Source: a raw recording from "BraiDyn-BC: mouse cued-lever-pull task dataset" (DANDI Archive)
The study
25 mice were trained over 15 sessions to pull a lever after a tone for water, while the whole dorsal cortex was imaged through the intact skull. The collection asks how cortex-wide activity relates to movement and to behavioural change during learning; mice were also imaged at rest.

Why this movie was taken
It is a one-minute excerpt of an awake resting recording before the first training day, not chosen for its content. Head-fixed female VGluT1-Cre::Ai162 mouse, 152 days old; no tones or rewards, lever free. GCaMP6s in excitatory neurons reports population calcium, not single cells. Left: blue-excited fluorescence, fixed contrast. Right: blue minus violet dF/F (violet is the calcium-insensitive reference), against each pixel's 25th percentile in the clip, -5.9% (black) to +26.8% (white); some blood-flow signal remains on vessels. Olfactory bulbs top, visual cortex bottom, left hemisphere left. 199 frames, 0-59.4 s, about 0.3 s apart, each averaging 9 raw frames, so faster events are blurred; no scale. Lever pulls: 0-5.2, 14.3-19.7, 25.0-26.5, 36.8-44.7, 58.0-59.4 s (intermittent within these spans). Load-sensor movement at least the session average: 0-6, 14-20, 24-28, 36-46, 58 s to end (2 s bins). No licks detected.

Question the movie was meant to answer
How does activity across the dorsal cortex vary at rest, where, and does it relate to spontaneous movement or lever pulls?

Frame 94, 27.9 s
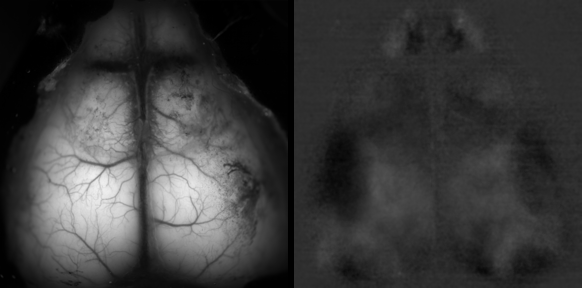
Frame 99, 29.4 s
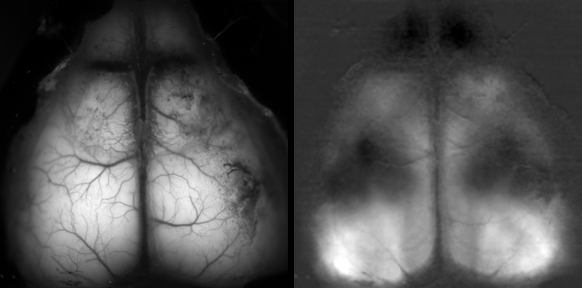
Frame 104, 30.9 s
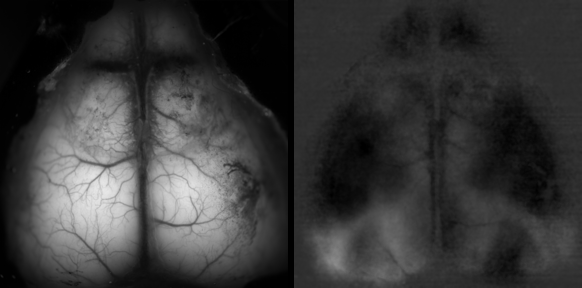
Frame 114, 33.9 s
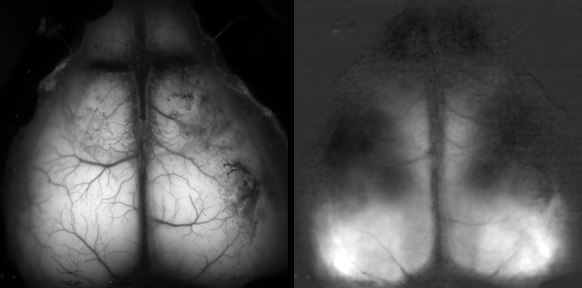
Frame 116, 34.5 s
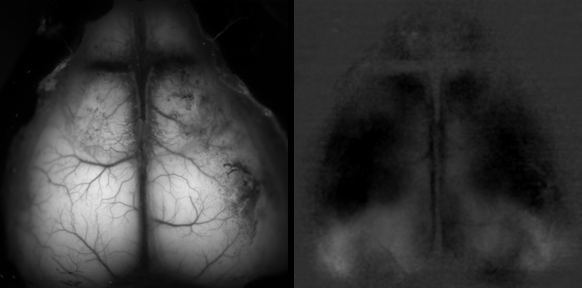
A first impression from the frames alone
Slow bilateral burst train in visual cortex during stillness. Seen: both posterior fields brighten strongly and collapse repeatedly (bright at 29.4, 30.3, 32.1, 33.9, 35.4 s; dim at 28.8, 30.9, 34.5 s), with no pulls and low load-sensor movement; intervals are about 1 s. A similar single event occurs at 10.5 s, but none occurs in the later still period (47-57 s). Inference: a less alert thalamocortical state, repeated eye movements or blinks, or a light change. The train is not explained by the behaviour recorded, and stillness alone does not produce it.

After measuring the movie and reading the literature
Repeated brief flashes in still mouse's visual cortex
In one mouse keeping its body still, the visual areas on both sides of the brain, together with the midline cortex, lit up eight or nine times in about eight seconds, each time for about half a second; similar single flashes recurred in that mouse's two later recordings, but their cause could not be tested here.

What caused these flashes is untested: eye video, raw violet and 30 Hz traces, and EEG were not available. What is seen is firm. In one mouse, in one of six movies, both visual fields rose by roughly 9-26% at each onset and fell back, eight or nine times between 28.2 and 35.4 s. Medial, probably retrosplenial, cortex followed (r 0.97); frontal cortex and olfactory bulb did not. Gaps were 0.9-1.5 s, without proof of a rhythm. No pull or notable load movement occurred. Two other still stretches were flat, and one held a single event at 10.5 s.

Most flashes last about 0.4-0.5 s; the clip's other peaks last 0.9-4.4 s. The blue panel alone shows them, the background is flat, and a burst-locked shift of 0.1-0.16 pixel is worth only 0.3%. I read that shift as registration bias, but two movies show no raw correlation, so a small twitch is possible. Averaging did not create the train, though it may hide faster structure inside each flash.

Similar single events occur in two of two later sessions of this mouse, 15 and 6, and once each in two of three other mice, both times beside a pull or tone. The third mouse has none at the main threshold but several at lower ones. In this mouse the events are neither tied to nor clearly apart from recorded behaviour: 0 of 7, 8 of 15 and 1 of 6 lie within 0.6 s, compared with 45-62% by chance. Task engagement does not abolish them, which weakens low alertness as a requirement without excluding brief lapses.

My leading explanation, at 40%, is a spontaneous volley of the visual-retrosplenial network. The nearest paper opened, PMC12894671, reports half-second spontaneous 5-Hz bouts in V1 and retrosplenial cortex of awake mice. Its rate is far lower, and 5 Hz cannot be seen here. Eye events (25%) are invisible to the load sensor, though published head-fixed saccades are rarer. Drowsy, REM-like activity (15%) fits the map, but pulls lie 1.7 s before and 1.4 s after. Interictal-like events (14%) share size and spacing, but favour other cortex, and the authors report none.

The source text read does not describe the train. What is left as new is a dense run of a known kind of event, seen once. The public 30 Hz data and eye video would settle much of it.

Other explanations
1. Eye movements, blinks, pupil: about 25%. FOR: load sensor cannot see the eye; saccades drive V1 without retinal input. AGAINST: head-fixed saccades 3.1/min in PMC9534749, against 8-9 in 8 s; eye bursts did not track occipital activity in wakefulness in PMC9653484. Untested here.
2. Drowsy/REM-like occipital activity: about 15%. FOR: in PMC9653484 visual+retrosplenial activation with low sensorimotor activity occurs in REM, NREM and drowsy wake. AGAINST: pulls 1.7 s before and 1.4 s after; events in task sessions. Untested: no EEG or pupil.
3. Interictal-like activity: about 14%. FOR: brief, bilateral, >10%, spacing near 0.5-1 s and overall 0.1-0.25/s, as in PMC5604087; Ai162 carries tTA2; mouse 127 has brief whole-cortex events. AGAINST: those prefer antero-lateral cortex; peaks here are no larger than the movement peak at 15.3 s; authors report none. Untested: no LFP.
4. A real light change: about 4%. Darkness and sealed eye gaps, flat background; a retinal flash is not strictly excluded.
5. Motion, registration or blood flow as cause: about 2%. Size is far too small. Registration bias by brightness is my reading of the shift: fitted signs agree in six movies (visual negative, frontal positive). AGAINST that reading: raw visual-shift correlation is -0.09 and -0.01 in mice 127 and 117, and at 36.9 s visual rises without the usual shift. A real micro-twitch accompanying bursts therefore remains open.

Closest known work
NEAREST, PMC12894671 (opened): SAME, spontaneous ~0.5 s V1 and RSC bouts in awake mice; motor and barrel areas spared (shown for evoked bouts). DIFFERS, voltage, 5 Hz within the bout, median 0.025/s. LEFT AS NEW: only a dense run, 8-9 events in 8 s, in one clip of one mouse.
PMC9653484 (opened): SAME, transient visual+retrosplenial activation in widefield calcium. DIFFERS, sleep with EEG; in wake mainly drowsy.
PMC5604087 (opened): SAME, brief, bilateral, >10%, similar spacing. DIFFERS, antero-lateral, mainly Emx1/Ai93.
PMC9534749 (opened): saccade drive of V1; DIFFERS, electrophysiology, no trains.
PMC9876570, PMC7096182 (abstracts): retrosplenial activity around ripples. PMC6510533 (abstract): ongoing bilateral fluctuations.

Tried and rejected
Rejected: light leak onto the image and duplicated frames; motion as the source of the brightness; equal violet bursts, by inference only.
Not shown: strict rhythm; a link, or an avoidance, between brief events and recorded behaviour; an individual trait, dropped because 4 mice and a threshold-dependent count cannot support it.
AVERAGING: 9-frame averaging cannot invent a 10-25% rise, but sets the apparent width and could hide or alias faster structure. Boxcar plus a 0.4 s decay passes about 2% at 4.4 or 5.6 Hz and 6.5% at 2.3 Hz, all of which would alias near 1 Hz: a pure fast oscillation would have to be implausibly large, but several volleys inside one flash are not excluded. The 25th-percentile baseline sets percent values, not the train; the blue panel alone shows it. The clip was not chosen for content, but one minute gives no rate.
Literature searches found no exact match.

